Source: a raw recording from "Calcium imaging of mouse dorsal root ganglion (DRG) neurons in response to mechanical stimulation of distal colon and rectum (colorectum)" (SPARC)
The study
Colorectum, spinal nerves and T12 to S1 DRGs are removed together and kept in warm Krebs solution. The dataset covers many mice and ganglia, to characterise mechanical and chemical sensitivity of colorectal afferents and map their locations.

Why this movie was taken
One of many routine recordings, not chosen for what it shows. T13 ganglion, female mouse, 17.5 weeks, zymosan group (treatment details not given). The stimulus, read from the file name, is probably graded colorectal distension (15 to 60 mmHg steps); onset times are not recorded. VGLUT2 sensory neurons express GCaMP6f (brighter when calcium rises); only a small share of a ganglion's neurons serve the colon. Widefield, live ex vivo. Top: fluorescence as deposited, reduced in size. Bottom: same field, aligned, each spot's rise over baseline relative to its surroundings (black none, white 4%), lightly smoothed in space and time. It hides field-wide changes; focus shifts, movement or debris can light it up, and rings or crescents during tissue shifts are probably dust. 175 frames, 0 to 34.8 s, about 0.2 s apart; one frame in 12 kept, so brief events can be missed. Scale unknown.

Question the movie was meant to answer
Do any neurons in this ganglion change calcium during the recording, and if so where and when?

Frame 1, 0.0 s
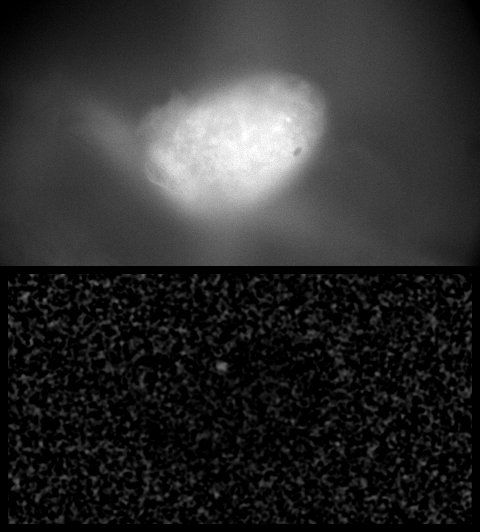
The T13 dorsal root ganglion holds the cell bodies of sensory neurons whose axons split, one branch running to peripheral tissue and the other toward the spinal cord. It glows as a packed oval of VGLUT2 neurons, with a dimmer strand, probably its nerve or root, leaving one end. The few neurons that serve the colorectum have stretch-sensitive endings in the gut wall. Distension opens mechanically gated channels there, and if the endings reach threshold, action potentials travel up the axon and invade the soma. Voltage-gated calcium channels then let calcium in, and GCaMP6f brightens within a fraction of a second and fades more slowly. The recording asks which somata respond to probable stepped distension; zymosan, used elsewhere to inflame the colon, can sensitise such afferents.

At the start the ganglion is mostly quiet. The broad glow is resting GCaMP6f fluorescence and overlapping out-of-focus cells, so it does not indicate firing. One compact, roughly soma-sized spot just inside the ganglion's margin already stands above its surroundings. This is probably a single neuron with raised calcium, from spontaneous firing or a stimulus already under way, though a small focus shift could mimic it. Its time course should help decide.

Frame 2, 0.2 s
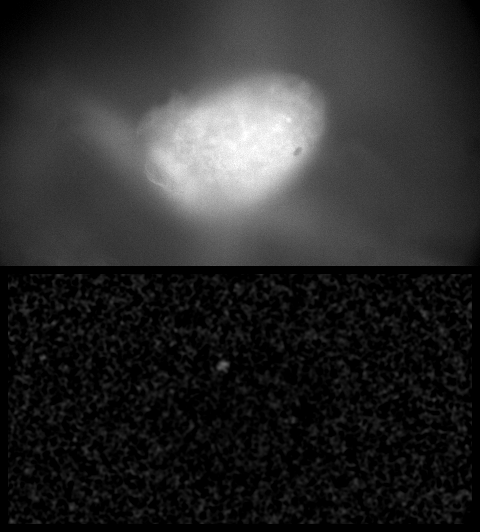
The same candidate neuron just inside the ganglion's margin keeps its calcium raised. Its soma-sized signal stays in place and about as strong as before, while the faint specks elsewhere change between frames and several lie outside the ganglion, so they are noise rather than cells. Persistence makes random flicker less likely, although temporal smoothing means these two frames are not fully independent, and a small focus change could still contribute.

In other neurons, somatic GCaMP6f signals take from several hundred milliseconds to seconds to fade, because calcium must be pumped out or taken into stores and must also unbind from the indicator. A steady signal over 0.2 s therefore fits either the tail of a recent burst or continued firing. No second neuron has clearly joined it, so there is no sign yet of several afferents being recruited together by distension.

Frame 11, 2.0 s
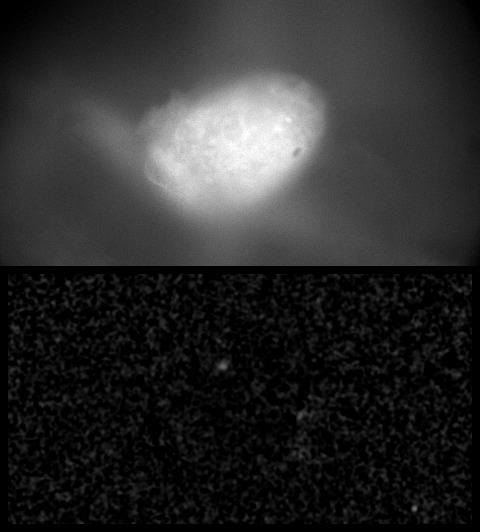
The candidate neuron near the ganglion's margin still holds its calcium above baseline after 2 s, but not steadily. Its signal stays on the same soma-sized spot, sags to about two thirds between 0.4 and 1.2 s, and is back at full strength by 1.6 s. The sag and recovery are larger than the local noise and also appear in the unprocessed fluorescence. A single brief burst should only fade. In GCaMP6f neurons of this kind, transients already start to sum when spikes come faster than about one every 2 s (PMC6513768), so low-rate ongoing firing, with each spike adding calcium before the last is cleared, is probably the better explanation. A later fall in this cell's fluorescence, or a focus change, could still make it look raised.

No second neuron has convincingly joined it. The new diffuse patch lies over the dark speck and the ganglion's adjacent edge, and the speck itself has shifted, so the patch reflects movement. The small bright point far from the ganglion cannot be one of its somata. One persistently active cell with no recruitment looks more like spontaneous activity than a response to a new distension step, though without onset times this remains a guess.

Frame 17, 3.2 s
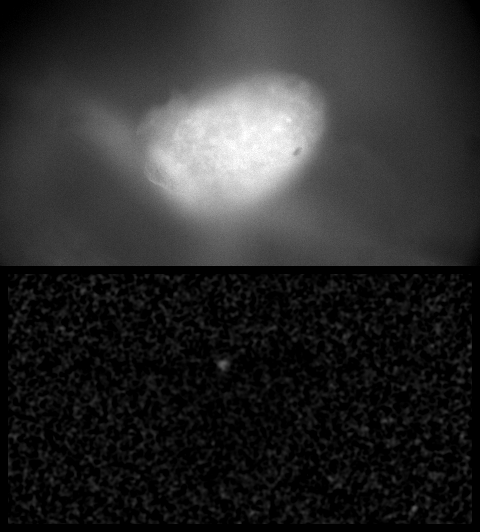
The candidate neuron near the ganglion's margin still holds its calcium above baseline after more than 3 s, with its soma-sized signal fixed in place and showing no clear rise or decay. Calcium entry and clearance are probably near balance in this cell, as expected if spikes keep arriving at a low, fairly regular rate.

The diffuse patch over the dark speck and neighbouring edge faded into the noise by about 3 s, which fits tissue shifting and settling better than a cell response. The candidate did not rise or fall with it, so that particular movement is unlikely to explain its signal, though a slower focus drift still could.

No other soma has joined. Either no distension step began in this interval, or any step stayed below threshold for the colorectal afferents in view; the frames cannot separate these. A steady plateau also cannot show whether this neuron serves the colon at all.

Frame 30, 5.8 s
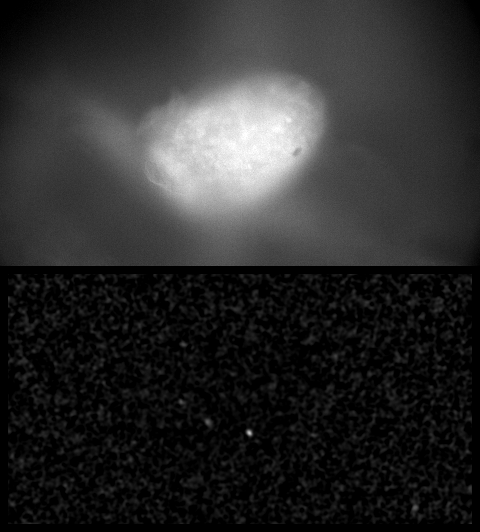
A second neuron, deep within the ganglion, has begun a calcium transient. Its compact signal first appears at about 5.0 s, is strong by 5.4 s and stays high at 5.8 s. A rise this fast in one fixed spot fits a burst of spikes opening somatic calcium channels faster than pumps can clear the calcium. By 5.8 s a weaker neighbour has probably joined it, with a still fainter possible one further toward the nerve end. Another faint speck lies just outside the ganglion, so the weakest signals may be noise or slight movement.

The staggered onsets could mean a distension step is recruiting afferents with different thresholds, but chance spontaneous firing is also possible.

The first candidate faded between 3.2 and 4.0 s, so its apparent balance of calcium entry and clearance did not last. It probably stopped firing, though a focus change could also have removed its signal.

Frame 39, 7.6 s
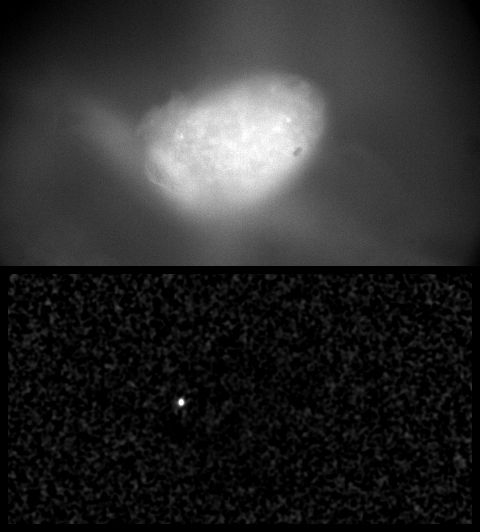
A third neuron, toward the nerve end of the ganglion, is now taking up calcium strongly. It is the faint candidate from 5.8 s, and it rises in two steps. A modest rise that began near 5.6 s crests at about 6.0 to 6.2 s and sags by 6.6 s; then calcium climbs steeply from 6.8 s, reaching roughly 9% over its level before the first rise by 7.4 s. From 7.2 s the soma also stands out in the unprocessed fluorescence. A few early spikes, partly cleared, followed by a denser burst that brings calcium in faster than it can be removed would give this shape. The height is clipped in the processed view, so its flat top does not show steady firing.

The other two neurons recover: the deep one has been falling since about 5.6 s, while its neighbour peaks near 6.2 to 6.4 s and then fades. Both declines fit calcium clearance after short bursts. Tissue detail stays as sharp as before, so defocus is an unlikely cause, and each signal stays fixed, which argues against one drifting particle.

The third neuron's first step and the neighbour's rise start almost together; only their main peaks are clearly staggered. That could reflect afferents with different thresholds and fast adaptation to a distension step, but the early cells' quick silence also fits spontaneous bursts.

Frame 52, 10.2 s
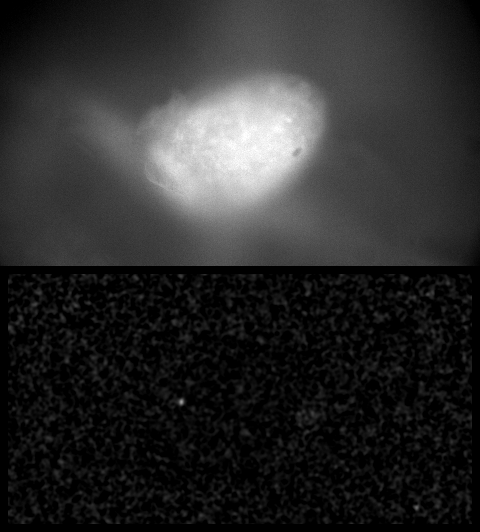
The third neuron, toward the nerve end, has passed its peak and is clearing calcium, but has not returned to baseline. Its signal is strong through 8.0 s and falls sharply to about half by 8.8 s. A small rise follows at 9.0 to 9.4 s, modest but also present in the unprocessed fluorescence, so a few new spikes probably interrupted the decay. The signal then holds a weak level to 10.2 s, when the soma barely stands out from its surroundings without processing. The quick fall suggests the dense burst ended and pumps and stores outpaced entry. The lingering signal could mean sparse continued spikes, as in an afferent that adapts to sustained stretch, or slow calcium release from mitochondria, known from other sensory neurons.

The first candidate, near the margin, brightens again on its original spot for about half a second, from 9.4 to 9.8 s. The dark speck does not shift at that moment, and a return in place makes slow focus drift a poorer explanation for its early signal, so this is probably a neuron firing a brief burst.

The faint, broad patch at 10.2 s lies beside the dark speck again, so it is probably tissue shift. Two cells active at unrelated moments look more like independent bursts than sustained recruitment by distension, though fast adaptation remains possible.

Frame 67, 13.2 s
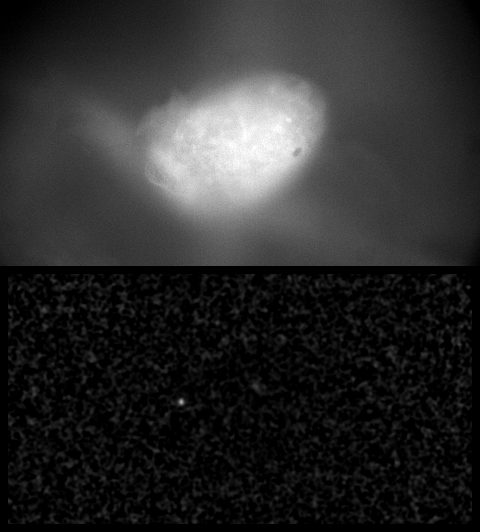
The third neuron, toward the nerve end, has probably kept firing sparsely instead of just clearing calcium from its earlier burst. Its signal holds or strengthens slightly to 11.2 s, weakens from 11.6 s to its lowest point at 12.4 s without vanishing, then climbs through every frame from 12.6 to 13.2 s on the same spot. Slow mitochondrial calcium release alone should taper off, so the renewed rise, more than a doubling over 0.8 s, favours new spikes reopening calcium channels.

The patch beside the dark speck fades by 11.6 s, just as this neuron dims, so a small tissue or focus shift may have contributed to the dip. The patch returns only faintly near 13 s, and a movement that small would not explain the neuron's climb.

A faint blur well inside the ganglion appears at 12.8 s and stays in one place to 13.2 s. It is weak and soft, as expected of a defocused neuron firing a few spikes, but too brief to count as more than a possible active soma. One neuron firing irregularly fits either spontaneous activity or a slowly adapting afferent under held stretch; without stimulus times, the frames cannot separate these.

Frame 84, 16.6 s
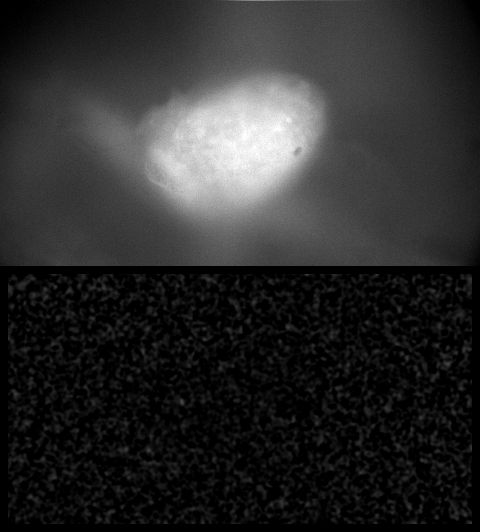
The third neuron, toward the nerve end, has fired through a second, longer bout and now appears to have fallen nearly silent. The rise at 13.2 s was real: its calcium signal stays raised on the same soma for over 2 s, strongest at about 15.6 s. Holding a plateau that long needs continued spikes to replace the calcium being pumped out, which strengthens the case against slow mitochondrial release. It then weakens by 16.0 s, halves again by about 16.6 s and is barely above noise there, a drop fast enough to fit clearance once firing stops. The ganglion scarcely moves or softens at this time, so defocus is an unlikely cause.

The deep blur seen at 13.2 s was gone by 13.8 s. The candidate near the margin brightens faintly on its old spot from 15.8 s, just as the third neuron declines, so it may be starting to fire again. The opposite changes also argue against a shared focus shift.

A neuron switching between bouts and silence looks more like irregular spontaneous firing than steady stretch coding, although the end of a distension step could also have silenced it.

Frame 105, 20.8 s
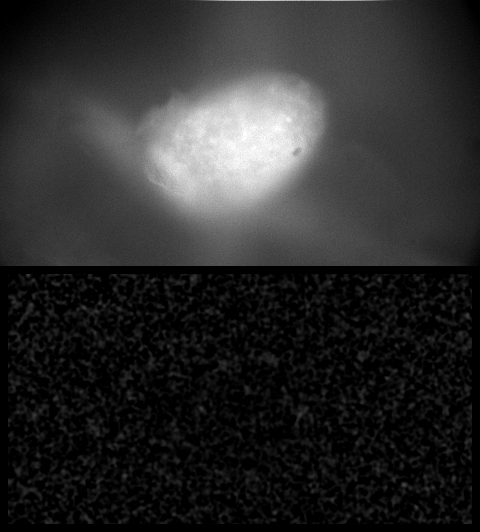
Three neurons fire in separate bouts. The third neuron, toward the nerve end, is lost in noise near 17.0 s, rises again from 17.4 s and peaks at 18.0 s. It sags briefly and peaks once more at 18.8 s, then is gone by 20.0 s. The return within about a second, in two steps, fits new runs of spikes reopening calcium channels, and the fade fits clearance once they stop. Its earlier silence was a pause.

The weak, broad patch just inside the ganglion's edge is the first candidate, back on its original spot. It brightens at 16.8 to 17.2 s, at 18.6 to 19.0 s and again from 20.2 s, fading between. Repeated returns to one place fit a slightly defocused neuron firing short bouts far better than a drifting focus.

A further soma, near the edge in the half away from the nerve end, rises at 19.8 s, peaks at about 20.2 s and is fading by 20.8 s. It rises before the dark speck starts to shift, so movement is an unlikely cause.

The bouts overlap loosely but start and stop at different times. This favours irregular spontaneous firing, though pulsatile gut stretch remains possible. The faint streak beside the dark speck is probably tissue shift.

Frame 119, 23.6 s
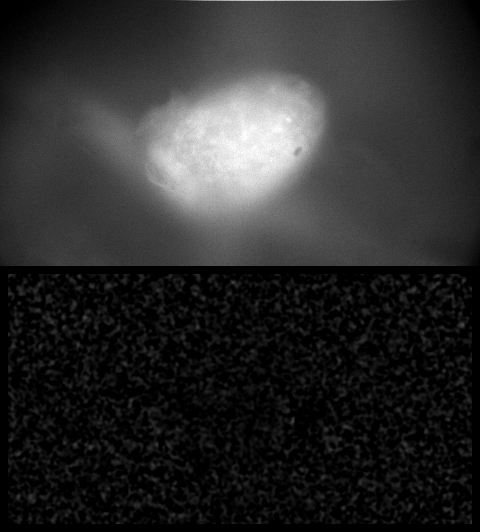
The ganglion goes largely quiet after 21.4 s, as the last bouts end. The candidate near the margin holds a weak signal on its usual spot until 21.4 s and is lost by 21.8 s, which fits calcium clearance after its latest spikes. The third neuron, toward the nerve end, does not repeat its strong bouts, so any spikes it fires are probably too few to lift GCaMP6f above noise.

A small, compact spot in the nerve-end half brightens for under a second around 21.0 s. It could be another soma firing once or twice, but the dark speck shifts at the same time, so this remains tentative. A broader, fainter patch nearer the edge at the nerve end, from 22.4 to 23.4 s, also coincides with a shift of the speck and is probably movement, as is the short streak beside the speck at 23.6 s.

This lull fits cells firing in separate spontaneous bouts. A pause between distension steps, or afferents that have adapted to held stretch, would look the same, and a calcium rise shared across the whole ganglion would be hidden by the local comparison.

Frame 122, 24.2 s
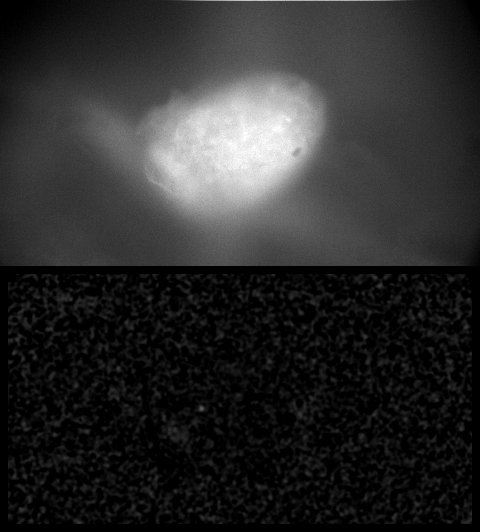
A compact soma in the half of the ganglion nearer the nerve end may be starting a new calcium transient, which would end the lull. Its spot is at noise level at 23.8 s, barely hinted at by 24.0 s and clear at 24.2 s. A rise within about 0.4 s fits a few spikes opening somatic calcium channels, but it is weak and rests mainly on one frame. These frames alone do not establish whether this is one of the earlier active neurons.

A broader, dimmer glow beside it, closer to the ganglion's edge, grows over the same two frames. It could come from a deeper, defocused neuron. However, the dark speck shifts slightly and gains a faint rim at the same moment, so tissue movement or a focus change may explain the glow and even part of the compact signal. If the spot persists or strengthens once the tissue settles, firing becomes the better explanation. Near-simultaneous onset alone is not evidence of distension recruiting both.

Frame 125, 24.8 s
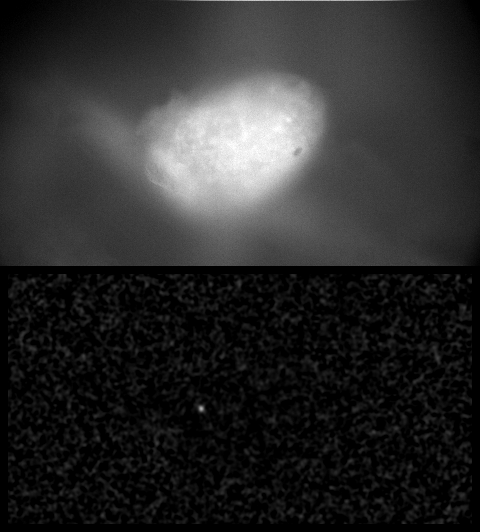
The compact soma in the half of the ganglion nearer the nerve end is firing, and its calcium has climbed to a plateau. Its signal strengthens stepwise from 24.2 to 24.6 s on the same spot and holds at 24.8 s. A single spike's calcium usually peaks sooner and then decays, so a climb lasting about 0.8 s from noise level probably reflects a short train, each spike adding calcium before pumps and stores clear the last. Temporal smoothing stretches the rise somewhat. The levelling suggests entry and clearance are now near balance.

The broader glow beside it does the opposite, weakening and merging into noise by 24.8 s, as does the faint signal around the dark speck, which is moving back to its place. Tissue shift or a focus change therefore explains these better than a second, deeper neuron, and the soma's continued rise without them passes the test set in the last note.

No other soma joins. One cell starting alone after a lull fits spontaneous firing, or a single afferent crossing its threshold during distension.

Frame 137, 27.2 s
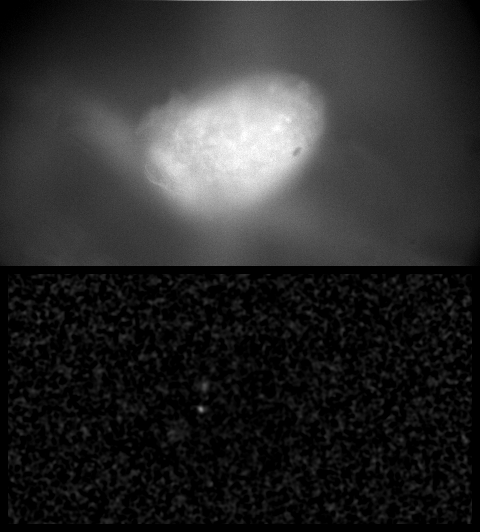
The compact soma in the half nearer the nerve end has fired a second bout, and a neighbour has become active alongside it. The first neuron's calcium signal holds to 25.2 s, halves by 25.8 s as clearance outpaces entry, then returns sharply to peak at 26.4 s, which needs new spikes, and eases by 27.2 s. The neighbour emerges at 25.8 s, peaks near 26.8 to 27.0 s and is fading by 27.2 s. Its broader, softer signal probably comes from a larger or deeper, defocused soma.

The two cells peak at different times and change in place, so a shared focus shift explains them poorly. Their overlap could reflect shared gut stretch, chance, or coupling through the satellite glia around neighbouring somata. Glial coupling increases in mice with colonic inflammation (PMC4602093) but is not shown here.

The diffuse glow closer to the edge returns weakly at 25.2 and 27.2 s. Both times the dark speck shifts with it, as it did at 24.2 s, so tissue movement remains the better explanation for the glow, although an intermittently active deep neuron is not excluded.

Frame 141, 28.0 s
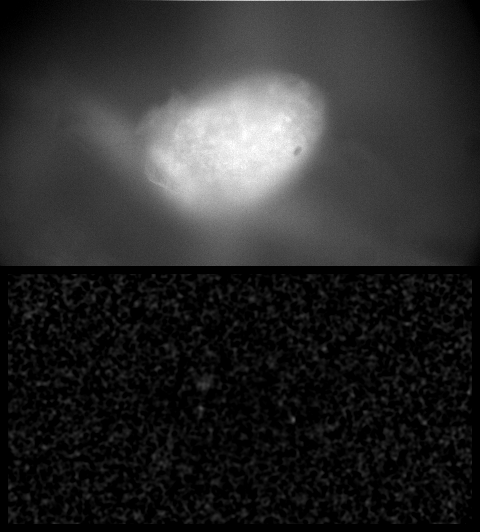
The compact soma in the half nearer the nerve end has probably stopped its second bout and is clearing calcium, while its neighbour briefly fires again. The compact cell's signal falls steadily from 27.2 s to a faint remnant at 28.0 s, as expected when pumps and stores outpace entry. The neighbour strengthens by 27.6 s, holds to 27.8 s and dims at 28.0 s, so the fade noted at 27.2 s was only a dip, and a few new spikes probably followed. Opposite changes in adjacent cells argue against one shared calcium wave or a tightly coupled pair, and fit separately timed firing.

Tissue detail softens slightly by 28.0 s, so defocus may hasten the compact cell's loss and broaden its neighbour. The small bright spot from 27.8 s abuts the dark speck, which shifts a little, so it is probably movement. The diffuse glow nearer the edge sinks into noise by 27.8 s as the speck moves back, so it too probably reflects tissue movement.

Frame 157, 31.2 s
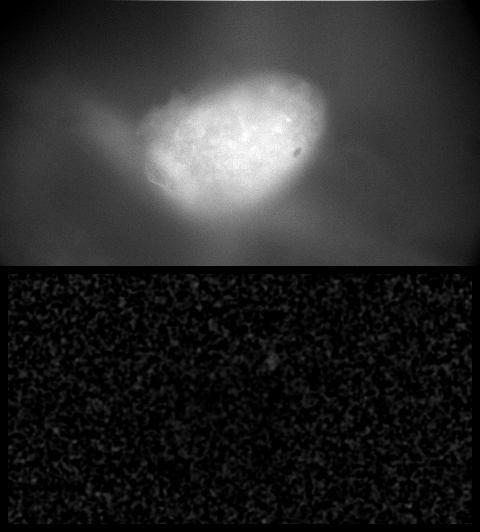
The ganglion returns toward a lull as both recently active neurons clear their calcium. The broader neighbour is lost in noise by 28.6 s, while the compact soma dims close to noise by then and leaves at most a trace. With few or no new spikes, pumps and stores can bring calcium back down, and neither cell clearly restarts through 31.2 s.

The third neuron, toward the nerve end, is not quite silent. It brightens weakly on its old spot at 28.4 to 28.6 s, then lingers near noise level. This small step fits one or a few spikes adding calcium that is soon cleared.

From 30.8 s a soft, weak patch builds over three frames inside the ganglion, near the edge in the half away from the nerve end. It lies on the soma that brightened near 20 s, so that neuron is probably starting to fire again. A fainter patch toward the nerve end at about 29.4 to 29.6 s appears with a shift of the dark speck and does not last, so it is probably movement. The spot beside the speck at 30.2 and 30.6 s again probably reflects movement.

Separate bouts followed by near silence remain compatible with spontaneous firing, or with afferents that adapted or lost their distension stimulus.

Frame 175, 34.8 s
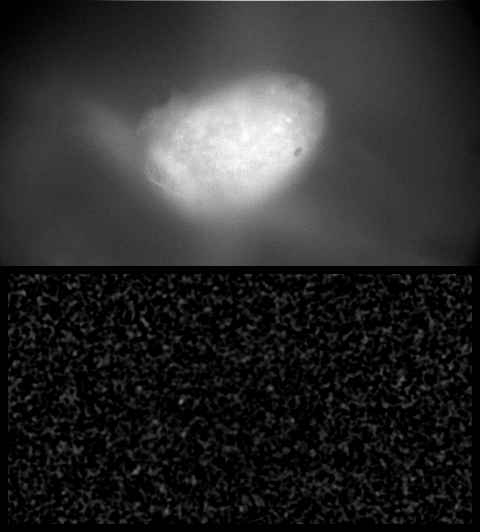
The recording ends with three neurons seen earlier firing again. The soma near the edge, in the half away from the nerve end, peaks at 31.6 to 31.8 s, sags by 32.4 s, recovers slightly near 32.8 s and nears noise at 33.2 s. It peaks again as strongly at 33.8 s and is weak by 34.8 s. These returns in place favour repeated short bouts with calcium clearance between them.

Toward the nerve end, the small spot at 31.6 to 32.4 s is the third neuron, which peaks at 32.0 s and has largely cleared by 32.8 s. The separate spot at 33.6 to 34.4 s is the compact soma that fired at 24 to 28 s; it peaks at 33.8 to 34.0 s, starting together with the edge soma although the two lie well apart. The third neuron may restart at 34.8 s, but this rests on the last frame, where noise is higher.

So several neurons did change calcium, at scattered sites, and some fired repeatedly in irregular bouts. That pattern leans toward spontaneous firing, but without stimulus times or proof of colonic projection, distension responses remain possible.

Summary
The T13 ganglion holds sensory-neuron somata. When spikes invade a soma, calcium enters through voltage-gated channels and GCaMP6f brightens; pumps and stores then clear the calcium. Stretch of colorectal endings is one possible spike source. Here most neurons stayed at resting fluorescence while about seven showed local rises of roughly 2 to 9%, several of them repeatedly. A neuron near the margin was raised from 0 s, faded between 3.2 and 4.0 s, and returned on the same spot at 9.4–9.8, 16.8–17.2, 18.6–19.0 and 20.2–21.4 s. A deep neuron rose from about 5 s and peaked at 5.4 s; a neighbour peaked near 6.3 s. A third neuron, toward the nerve end, rose in two steps from 5.6 s, peaked near 7.4 s, and fired further bouts at 12.6–16, 17.4–19.4 and 31.6–32.4 s, with a weak step at 28.4 s. A compact soma rose at 24.0–25.6, 26.2–28 and 33.6–34.4 s, overlapping a softer neighbour at 25.8–28 s. A soma near the edge away from the nerve end rose at 19.8–20.8 s and repeatedly from 30.8 s.

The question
Yes: several neurons changed calcium. Where and when is fairly clear for the strongest cells, but only partly for the whole ganglion. The best evidence is the deep neuron and its neighbour, the third neuron, and the compact soma, whose signals rise and fall in place and appear in the unprocessed fluorescence. The margin neuron is weaker but returns to one spot. It and the compact soma are also active in a recording of the same field with mucosal shear, and the margin neuron and the softer neighbour in another distension recording of this ganglion, which supports their being cells. A brief blur at 12.8–13.2 s lies on a site active in that distension recording. Signals beside the dark speck, and a diffuse glow that follows its shifts, are probably movement. Dim, deep or ganglion-wide responses could be missed. In lumbosacral recordings, this kind of preparation was given four distension steps of 5 s, and low-threshold afferents answered all four (PMC6513768). No cell here shows such a regular stepped pattern, but without stimulus times or proof of colonic projection, the movie cannot show whether distension caused any rise.

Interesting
1. At least three neurons (margin, third, compact) fired in irregular bouts separated by seconds of near silence. This could reflect unstable excitability, perhaps sensitised by zymosan, or pulsatile gut stretch. The repetition is fairly sure; the cause is not. Activity of the margin and compact cells under mucosal shear too fits spontaneous firing or afferents sensitive to both stimuli. Recording without any stimulus, then silencing the peripheral axon, in zymosan and control mice would help.

2. Between 5 and 7.5 s, three neurons peaked in an order running from well inside the ganglion toward the nerve end. A spreading satellite-glial signal or graded thresholds could do this, but the second and third cells began to rise almost together at 5.6–5.8 s, and the sequence did not recur in this movie or in the two other recordings of this field, so chance is likely. Repeated timed distensions, with and without purinergic block, would test it.

3. Four active sites (the neighbour, third neuron, compact soma and its softer neighbour) lie close together in the nerve-end half. They might share a target or be coupled through satellite glia, although the compact soma and softer neighbour peaked at different times, which argues against tight coupling. Confidence is low, since focus may favour this region. Colonic retrograde tracing, gap-junction block and focal imaging at several depths would test it.

